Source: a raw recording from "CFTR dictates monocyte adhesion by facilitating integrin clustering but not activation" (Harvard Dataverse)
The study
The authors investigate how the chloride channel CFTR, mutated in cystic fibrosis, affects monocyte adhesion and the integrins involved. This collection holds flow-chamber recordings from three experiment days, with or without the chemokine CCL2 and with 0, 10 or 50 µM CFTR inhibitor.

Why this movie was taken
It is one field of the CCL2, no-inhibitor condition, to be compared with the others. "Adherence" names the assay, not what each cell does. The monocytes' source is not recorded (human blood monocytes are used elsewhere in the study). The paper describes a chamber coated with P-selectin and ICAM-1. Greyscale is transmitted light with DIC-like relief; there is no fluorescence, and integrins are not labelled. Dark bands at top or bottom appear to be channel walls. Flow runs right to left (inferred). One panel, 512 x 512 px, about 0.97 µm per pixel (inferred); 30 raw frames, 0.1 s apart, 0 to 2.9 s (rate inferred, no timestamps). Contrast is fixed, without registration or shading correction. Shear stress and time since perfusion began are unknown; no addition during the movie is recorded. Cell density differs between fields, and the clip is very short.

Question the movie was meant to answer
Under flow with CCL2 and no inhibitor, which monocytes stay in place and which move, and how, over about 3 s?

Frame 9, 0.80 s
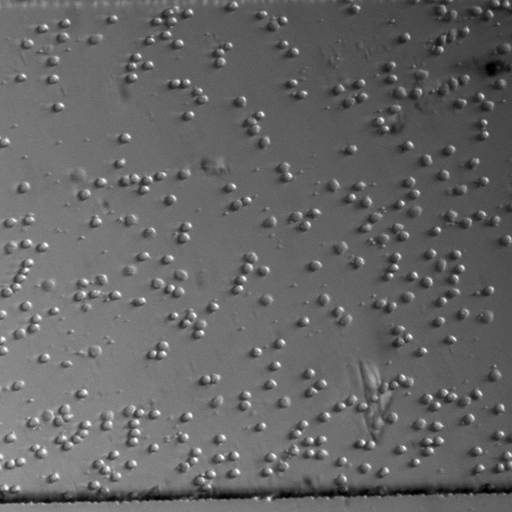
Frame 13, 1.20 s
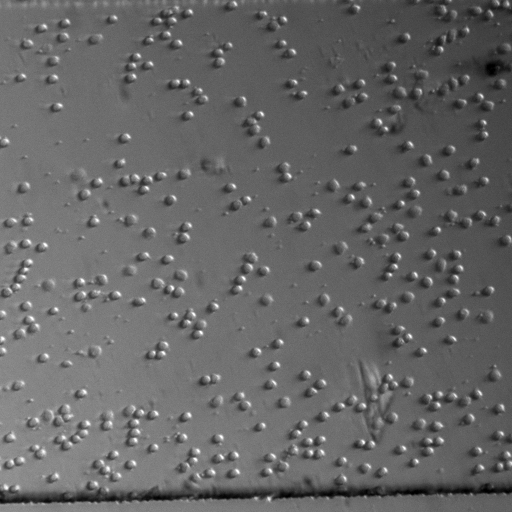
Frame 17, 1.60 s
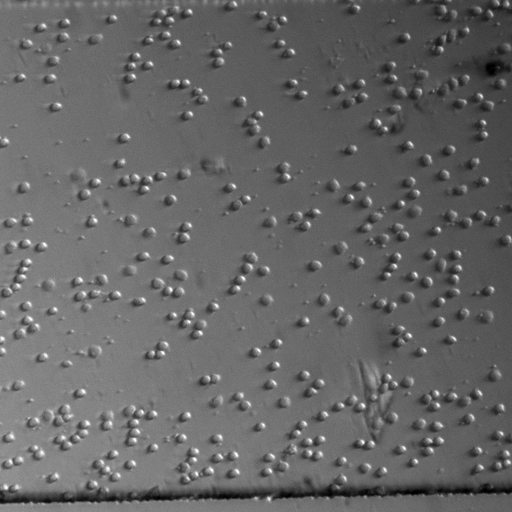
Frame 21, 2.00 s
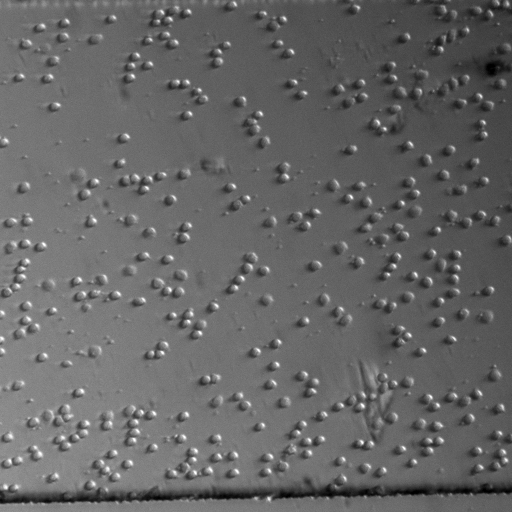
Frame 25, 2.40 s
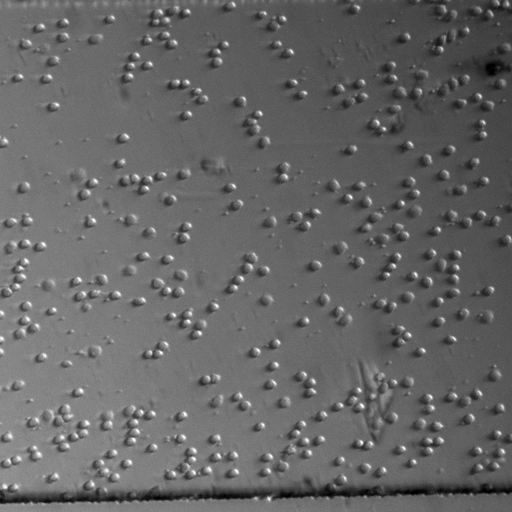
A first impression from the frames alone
Cells that let go abruptly had a neighbour just downstream of them. Frames: the cells lost or released at about 1.7 and 2.3 s were the upstream members of pairs. The jumping cell at 1.1 s passed a neighbour lying just downstream. In the cluster upstream of the patch, one member seems to creep into contact with a holder by about 1.6-1.7 s, before the cluster loses a cell at 1.8 s. Inference: rolling into a holder may lift the mover off the surface, shrink its contact area and expose it to faster flow, so collision would trigger release. This would make neighbours act in two opposite ways, dislodging cells that arrive from upstream and catching cells that pass. Caveats: only four events, many cells sit in pairs anyway, and which cluster member left at 1.8 s is judged by eye.

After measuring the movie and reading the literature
Touching neighbours accompany sudden jumps of creeping monocytes
In 28 of 34 sudden jumps or losses of slowly creeping monocytes under flow, the cell was touching another cell just before, although such cells spent only about 41% of their time in contact; whether the neighbour must lie downstream is not settled.

Monocytes creeping along an adhesive floor under flow are usually analysed one by one. The first reader proposed that cells let go when they run into a neighbour lying just downstream. The strict form of that claim is not established. With events and exposure labelled by one automatic rule, 16 jumps had a downstream neighbour and 5 only an upstream one (rate ratio about 2.5, p=0.08); my earlier hand labels overstated the difference, and uncurated data do not separate them.

What stands is broader. In six movies I accepted 34 large jumps or losses of creeping cells, by eye and unblinded, from 71 track ends. In 28 of 34 the cell was touching another just before, against 41% of mobile cell-frames; the comparison of downstream contact with no contact survives resampling by cell, uncurated data and separation of wall and interior. The excess comes from three CCL2 fields (25 of 26 events). The other three movies are too poor in events to test it: 3 of 5, 0 of 1 and 0 of 2. CCL2 field 6, with 46% of cells touching but few creeping, had no contact release, so touching alone is not enough.

The four named events are real. Two followed a visible approach. One pair touched throughout the clip. One was a leap past the neighbour rather than a loss. Cells seen pivoting round or over neighbours suggest obstruction: the cell is held up, its last bonds fail and it is carried past. That is inference. Lift-off, loss of contact area and faster flow are untested; a pale frame before one release fits departure during the exposure.

The imaging could contribute. The view is a two-dimensional projection, so going over a neighbour cannot be told from going round it. Frames 0.1 s apart blur fast cells. Three-second clips truncate each cell's history. My threshold of about half a cell may select contact, because a blocked cell must travel a diameter to pass; small steps show only about a twofold contact effect. Contact may therefore enlarge jumps rather than cause bond failure. Landing nearby is not special to contact, since 4 of 6 isolated events also have a new track close by.

The record and abstract report no such analysis, and the full paper could not be opened. The nearest paper opened, on tumour cells colliding with neutrophils, describes capture and lower drag in contact; microjumps from tether breaks are known in single cells. What remains new is the count by contact state, from one day. Blinded scoring of the 60 s recordings is the next test.

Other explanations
1. Tether-break microjumps without a neighbour effect. For: 6 of 34 large events and 14 of 34 small linked steps are in isolated cells; microjumps are published. Against: 28 of 34 large events are in contact. As the whole story: 0.15.

2. Jump-size selection: contact makes jumps larger (a blocked cell must travel a diameter to pass) without making bond failure more frequent. For: small steps show only about a twofold contact effect, large ones about tenfold (downstream against none). Against: losses alone are 5/1884 downstream against 2/7571 isolated (p=0.005), but on 7 events. As a major part: 0.45.

3. Geometry and traffic: movers catch slower cells and so end upstream. Against contact in general: exposure is restricted to mobile cells. For directional bias: downstream against upstream is not significant with matched labels. 0.35 for the directional part.

4. Tracking loss in crowds and unblinded curation. For: many contact track ends were false, and hand labels did inflate direction. Against: all 34 were seen as real displacements, isolated releases are found, and contact survives uncurated. Removes contact effect: 0.1. Removes direction: 0.45.

5. Wall zone. Against: the downstream-versus-none excess is present at 50 px or more from the edges (9/1235 against 3/5674) and nearer (7/649 against 3/1897), hand labels. 0.05.

6. Impact by a fast, unseen flowing cell. None seen, but 0.1 s frames blur them. 0.1.

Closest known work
Nearest: PMC3281875 (opened in passages), side-view micro-PIV of tumour cells approaching, colliding with, adhering to and detaching from adherent neutrophils. It reports capture on the downstream side and lower drag on touching spheres. Same: collision, passing and detachment states. Differs: two cell types, no release rate by contact state. Its lower drag in contact argues against 'faster flow' as the trigger. Left as new: a count of jumps by contact state among creeping monocytes.

PMC4928115 (opened in passages): single tether breaks cause microjumps of neutrophils on P-selectin; no neighbour role in the passages read.

PMC13685610 (opened in passages): same group; no neighbour analysis in the passages returned.

PMC7013535 (abstract only): single-cell catch-bond model with critical shear for detachment.

Recalled, not tested: work on cell-cell hydrodynamic interactions in rolling and on secondary tethering. Ten searches of open papers only, so absence from print is weakly supported.

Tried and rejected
- Downstream-specific excess at p=0.003 from hand labels: withdrawn. With automatic labels for both events and exposure it is p=0.08.
- Leapfrogging and re-sticking as special to contact: dropped. 4 of 6 isolated events also have a new track nearby, 19 of 34 overall.
- Lifting before release from lost contrast at f24: rejected, partial exposure fits.
- 'Abrupt release always follows collision': rejected. Pair (d) touched throughout; isolated releases occur in no-CCL2 field 2 at f16-17 and f18-19; a downstream member seems to leave first at f22-23.
- Four separate losses: rejected, the 1.1 s event is a leap.
- Track ends as a clean readout: rejected; only 34 of 71 were accepted.
- Not run: blinded scoring, randomised neighbour positions, the 60 s recordings (not offered here), and any CCL2 or inhibitor effect (density and mobility differ too much).

